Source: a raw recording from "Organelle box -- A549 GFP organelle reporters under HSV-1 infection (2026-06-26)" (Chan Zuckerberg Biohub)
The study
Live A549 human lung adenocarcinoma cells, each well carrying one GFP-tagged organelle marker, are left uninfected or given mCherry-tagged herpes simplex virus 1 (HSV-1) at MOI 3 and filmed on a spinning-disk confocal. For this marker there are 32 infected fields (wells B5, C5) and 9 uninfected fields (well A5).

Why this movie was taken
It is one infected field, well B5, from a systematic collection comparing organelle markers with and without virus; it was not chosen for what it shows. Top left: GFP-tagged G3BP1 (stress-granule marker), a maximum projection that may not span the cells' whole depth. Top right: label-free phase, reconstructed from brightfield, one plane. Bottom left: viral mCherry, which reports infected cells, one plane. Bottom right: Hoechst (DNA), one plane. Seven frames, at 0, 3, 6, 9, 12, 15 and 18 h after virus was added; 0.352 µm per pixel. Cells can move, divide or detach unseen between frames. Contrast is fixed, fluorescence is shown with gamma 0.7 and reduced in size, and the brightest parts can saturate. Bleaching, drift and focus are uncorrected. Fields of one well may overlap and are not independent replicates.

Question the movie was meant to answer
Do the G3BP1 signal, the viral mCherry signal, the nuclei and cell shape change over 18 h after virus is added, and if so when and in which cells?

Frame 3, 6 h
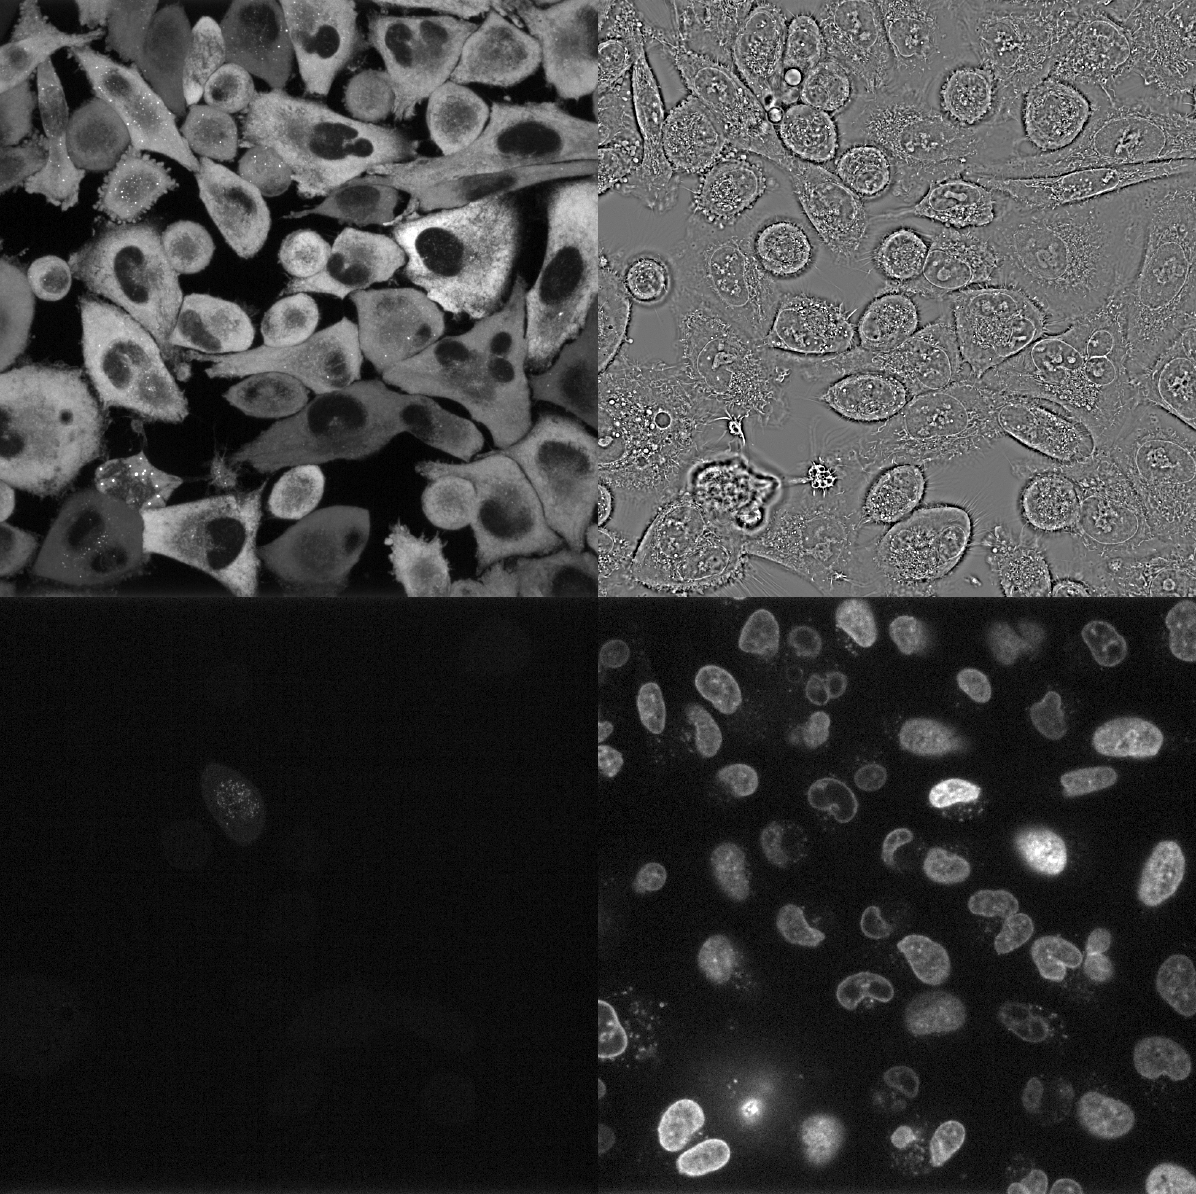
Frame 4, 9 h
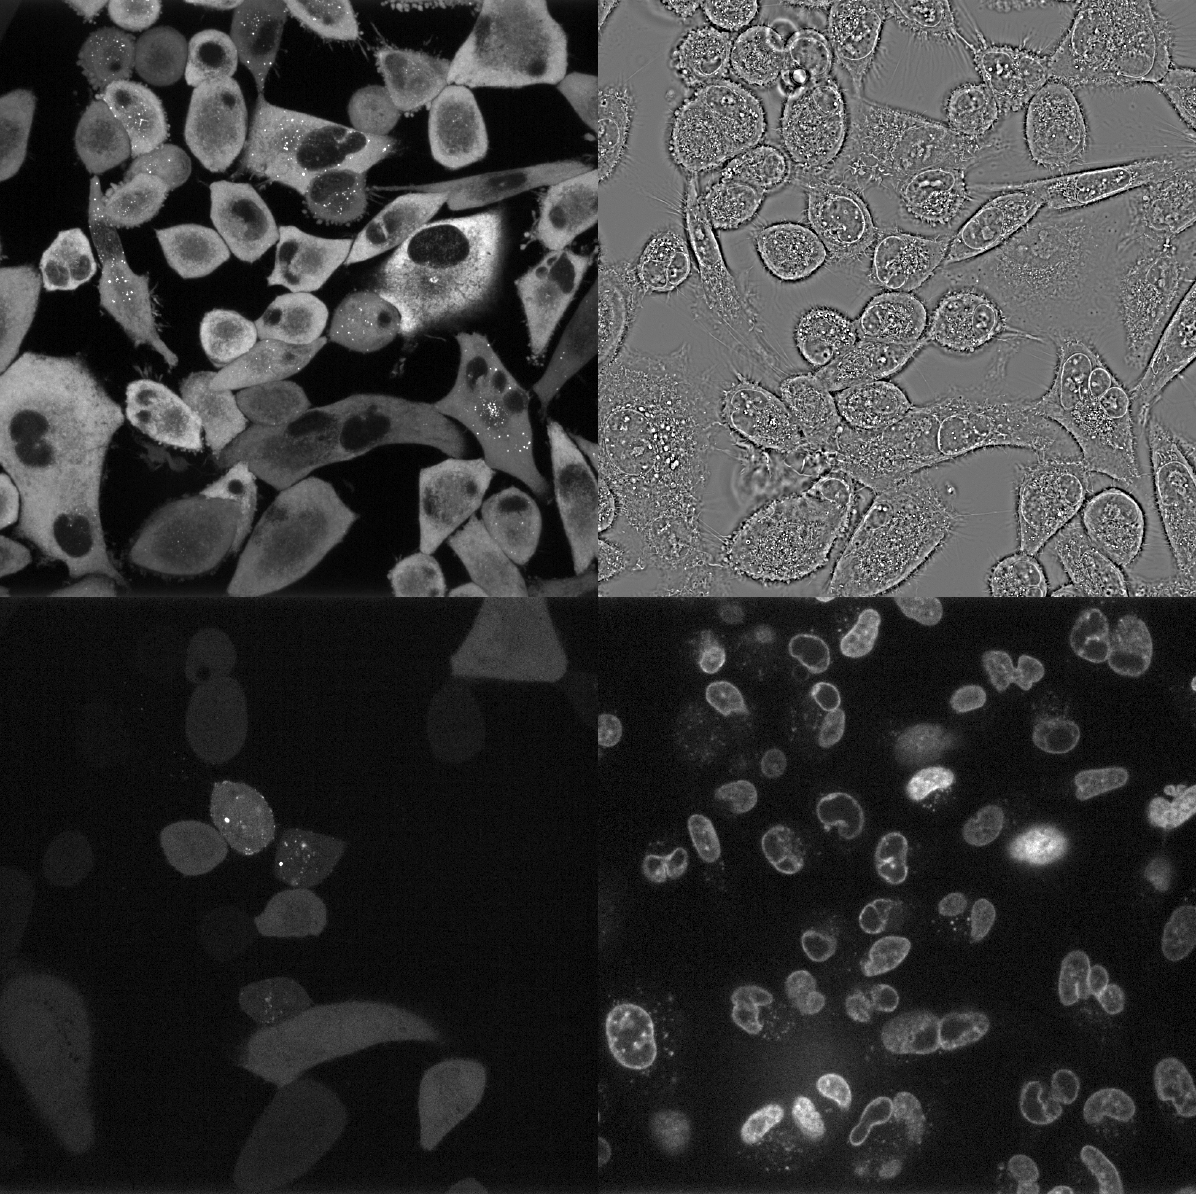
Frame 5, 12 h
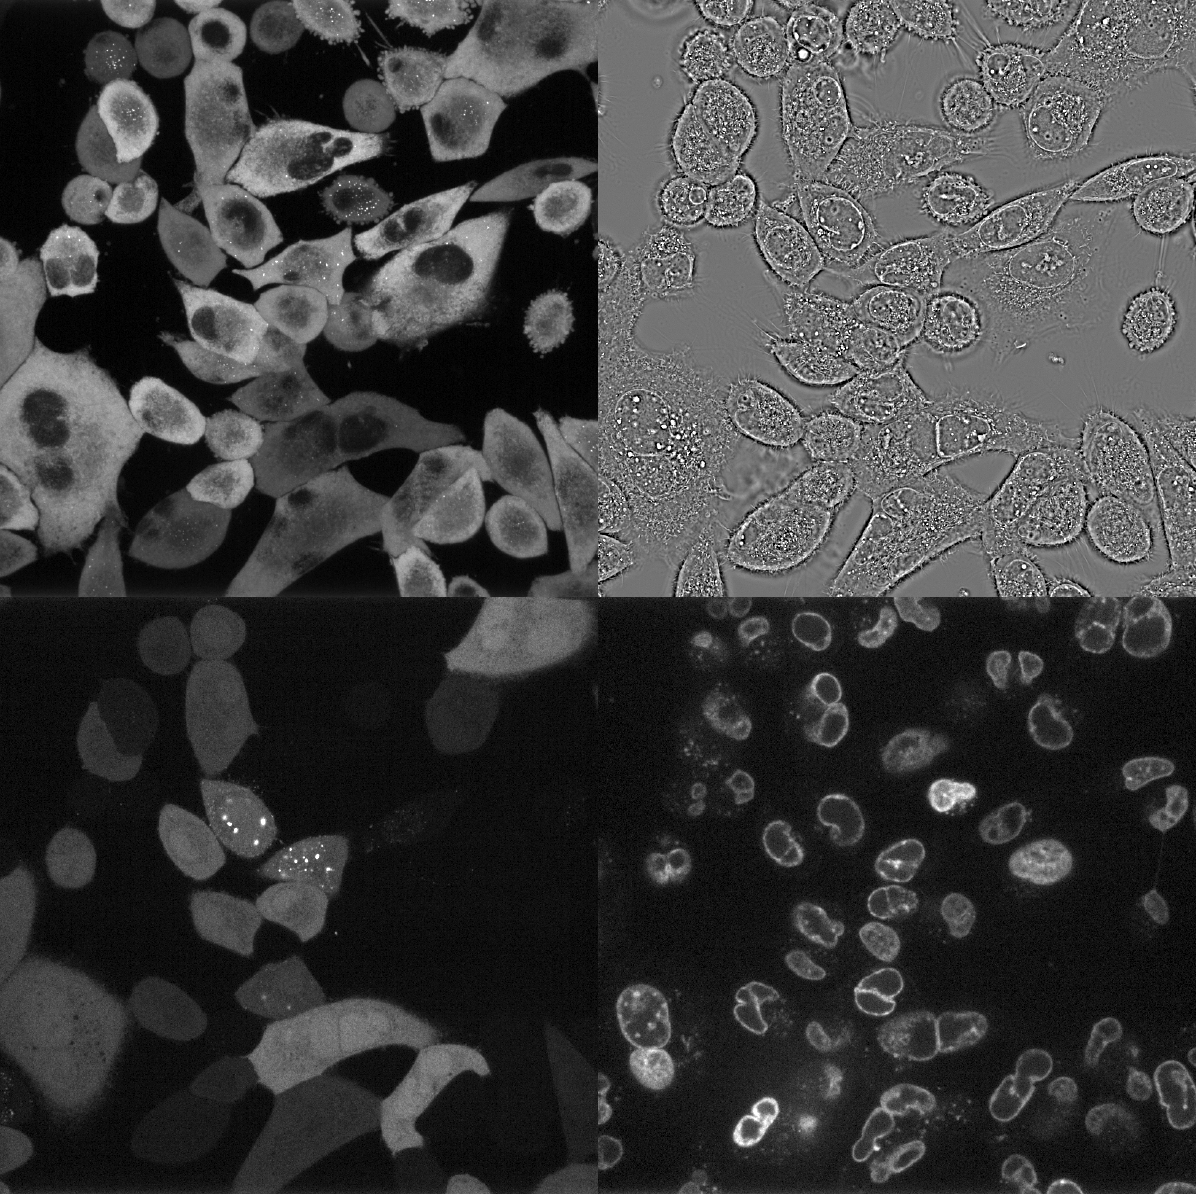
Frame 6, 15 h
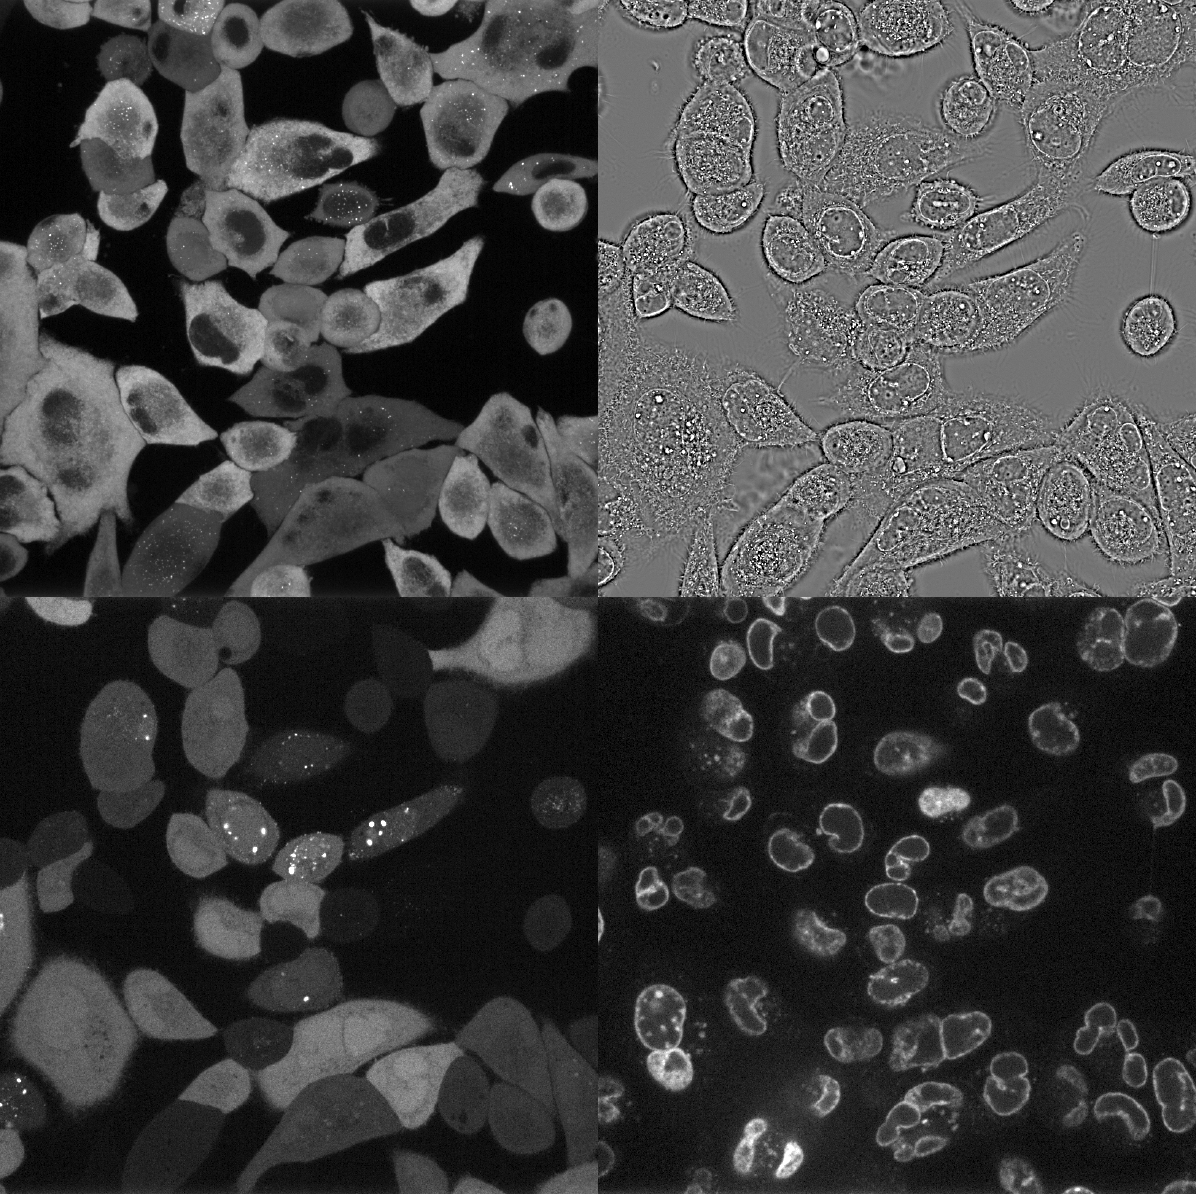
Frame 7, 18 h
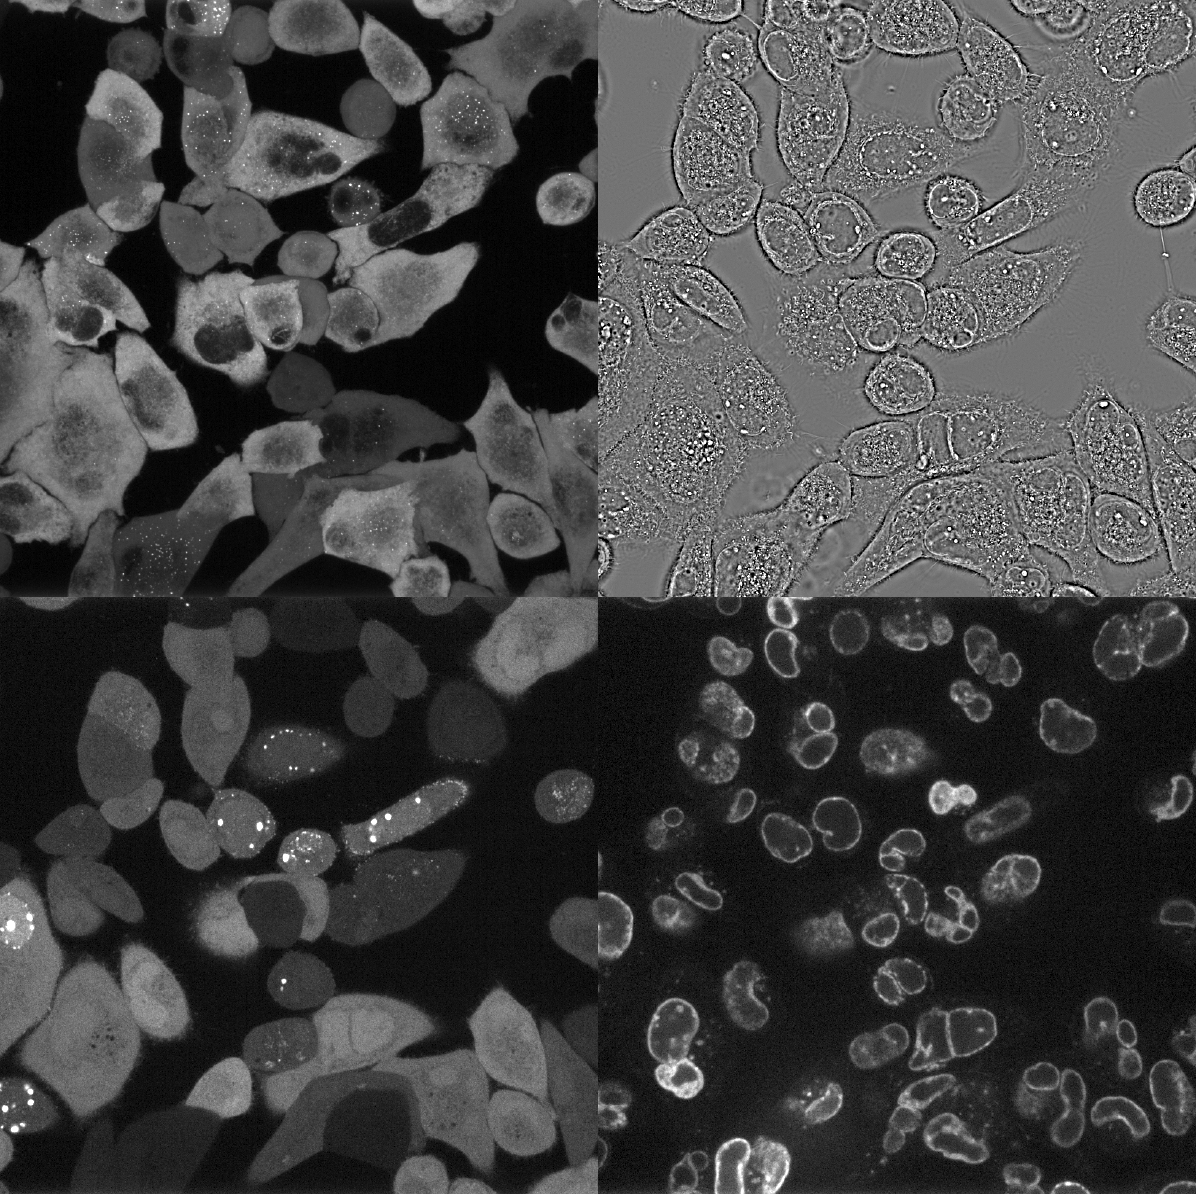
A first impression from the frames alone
One cell keeps G3BP1 granules for at least 9 h without detectable viral reporter while its chromatin marginates. Granules are visible at 9, 12, 15 and 18 h with no detectable mCherry, although almost every neighbour turns positive. At 18 h the nucleus is deeply bilobed with a chromatin rim, the pattern found in infected nuclei here. This may be a stalled infection in which sustained translational arrest blocks reporter synthesis. That differs from the transient granules of the two other cells. The nucleus was bright from 0 h, so unusual DNA content or cell state is an alternative.

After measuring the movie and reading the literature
Granule-bearing cell stays dark for viral reporter
In a dish where nearly every cell lit up with the herpes reporter by 18 hours, one cell showed small G3BP1 granules in all four frames from 9 to 18 hours without lighting up; two cells in another well look similar, but whether this cell was infected, or the granules hold the virus back, is untested.

First, what cannot be tested: the movies report no viral protein except mCherry, no viral DNA, no eIF2alpha phosphorylation and no translation. Stalled infection with translational arrest is therefore inference.

What is seen is one cell. It carries the brightest nucleus in the field from 0 h and can be followed in all seven frames. Contrasting G3BP1 puncta number 0 at 6 h, then 18, 25, 26 and 17 at 9, 12, 15 and 18 h. Its mCherry matches adjacent cell-free background (15.8 vs 15.5±0.14 grey levels at 18 h), while 170 of 180 nuclei in four infected fields are above 22. Granules may dissolve and re-form between frames.

The chromatin claim is weaker. The nucleus is bilobed at 12 and 18 h, but rim/core falls to 0.97 at 15 h and reaches 1.37 at 18 h, against 1.84 for mCherry-positive nuclei. Seven of 378 uninfected measurements reach 1.37. The interior stays stained. Hoechst is one plane, so focus alone could make the rim come and go; it does not prove infection.

Two cells in well C5, in 2 of 3 other infected movies, also hold granules over several frames with no mCherry at 18 h. Two others turn faintly positive at 15-18 h, so simple delay is a live rival. Uninfected cells with ten or more strict spots are rare (3 of 378 measurements), but individual uninfected cells were not tracked.

Population evidence is mixed. At 18 h, 5 of 10 reporter-low against 30 of 170 reporter-positive nuclei have granules (p=0.025); without this cell p=0.068. At 15 h there is no association (p=0.44), and nuclei in infected wells score as many strict spots at 0 h (24%) as later. Granule cells often express mCherry. Hoechst brightness does not predict mCherry over all cells at 12-18 h.

I favour a delayed, weak or abortive infection with a G3BP1 response (about 45%) over late infection (25%) or an unusual uninfected cell (25%). The puncta may be RNase L-dependent bodies, known in A549.

The record has no paper and no analysis. Nearest in print: live G3BP1-GFP A549 cells infected with Sendai virus, where granule-positive cells lose reporter until some look uninfected; Sindbis granule cells often never show viral protein. Abortive HSV-1 cells are known, and a review says granules do not accumulate with HSV-1 strains F and KOS. What remains is a small HSV-1 example of a known pattern. Tracking all 32 fields, then staining ICP4 and ICP8, would decide it.

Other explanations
1. Late or secondary infection, reporter not yet visible at 18 h (about 25%). For: two granule-bearing bright-nucleus cells turn faintly positive only at 15-18 h; puncta precede diffuse signal in neighbours. Against: granules already at 9 h.
2. Not productively infected; unusual pre-existing state or bystander stress (about 25%). For: brightest nucleus in the field at 0 h; low G3BP1-GFP; bright nuclei (>2x median) are 3 of 10 reporter-low vs 12 of 170 reporter-positive at 18 h, p=0.04, and 5 of 30 vs 10 of 165 at 15 h, p=0.06. Against: over all cells Hoechst brightness does not correlate with mCherry at 12-18 h; 12 of 15 bright nuclei are reporter-positive at 18 h; granules, bilobing and rim appear only later.
3. Artefact (about 5%): mCherry and Hoechst are single planes, GFP a projection. The plane can make or hide the rim (0.97 at 15 h) and rounding plus projection can raise the nuclear G3BP1 ratio. Projection does not easily create discrete granules, and Hoechst shows the mCherry-like plane cuts this cell; exact plane identity is not stated. Low G3BP1-GFP makes spots easier to detect than in brighter uninfected cells; gamma, 8-bit range and reduction limit weak mCherry detection.
Identity rival: few-pixel puncta resemble RNase L-dependent bodies, which form in A549 and need no phospho-eIF2alpha. Untestable here.

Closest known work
PMC10695362 (opened, passages): nearest. Live A549 G3BP1-GFP cells infected with reporter Sendai virus plus copy-back genomes; granule-positive cells had reporter so low some appeared uninfected. Differs: RNA virus, reporter appeared first and was then lost, granules dynamic. Left as new: only that one HSV-1-exposed cell (plus two similar) shows granules with no reporter seen at any frame.
PMC6548403 (opened, passages): Sindbis live imaging; granules precede mCherry protein and many granule cells never accumulate it. Differs: RNA virus, TIA-1/ZAP, often transient.
PMC6570482 (opened, passages): HSV-1 live imaging and scRNA-seq; large ICP4-negative abortive population; later cell-cycle cells express ~10-fold less virus. Fibroblasts, no granules in passages read.
PMC10374626 (opened, passages): HSV-1 single-cell states; abortive low-expressors; cell cycle does not explain variation.
PMC4810271 (opened, passages): review; granules not seen to accumulate with HSV-1 strains F and KOS, but late with vhs mutants.
PMC13431489 (opened, passages): GFP-G3BP1 cells with HSV-1, percent granule-positive scored; passages read do not track reporter-negative cells.
PMC7008361 (opened, passages): small G3BP1 RNase L bodies in A549 after dsRNA.
PMC6821131 (opened, passages): vhs-null viruses trigger PKR and granules.
PMC5378911, PMC6832731 (abstracts only): HSV-1 chromatin marginalisation.

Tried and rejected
First spot detector counted texture (more spots in uninfected than infected); >1.6x version noisy, 20-39% of uninfected nuclei scoring; >2x version kept. Its threshold and the mCherry cutoff of 22 were chosen after viewing, so all p-values are exploratory, uncorrected and treat cells in a field as independent. Hoechst vs mCherry over all cells: rho -0.21 at 9 h, none later (-0.08 at 18 h, p=0.27), so no general DNA-content effect. Residual mCherry in the target rejected: local background matches. Not run: tracking every granule cell, including in uninfected wells; testing the first reader's contrast with 'the two other cells' whose granules were transient; the other 28 infected fields (not available). Total Hoechst not used as ploidy: single plane, partly saturated.

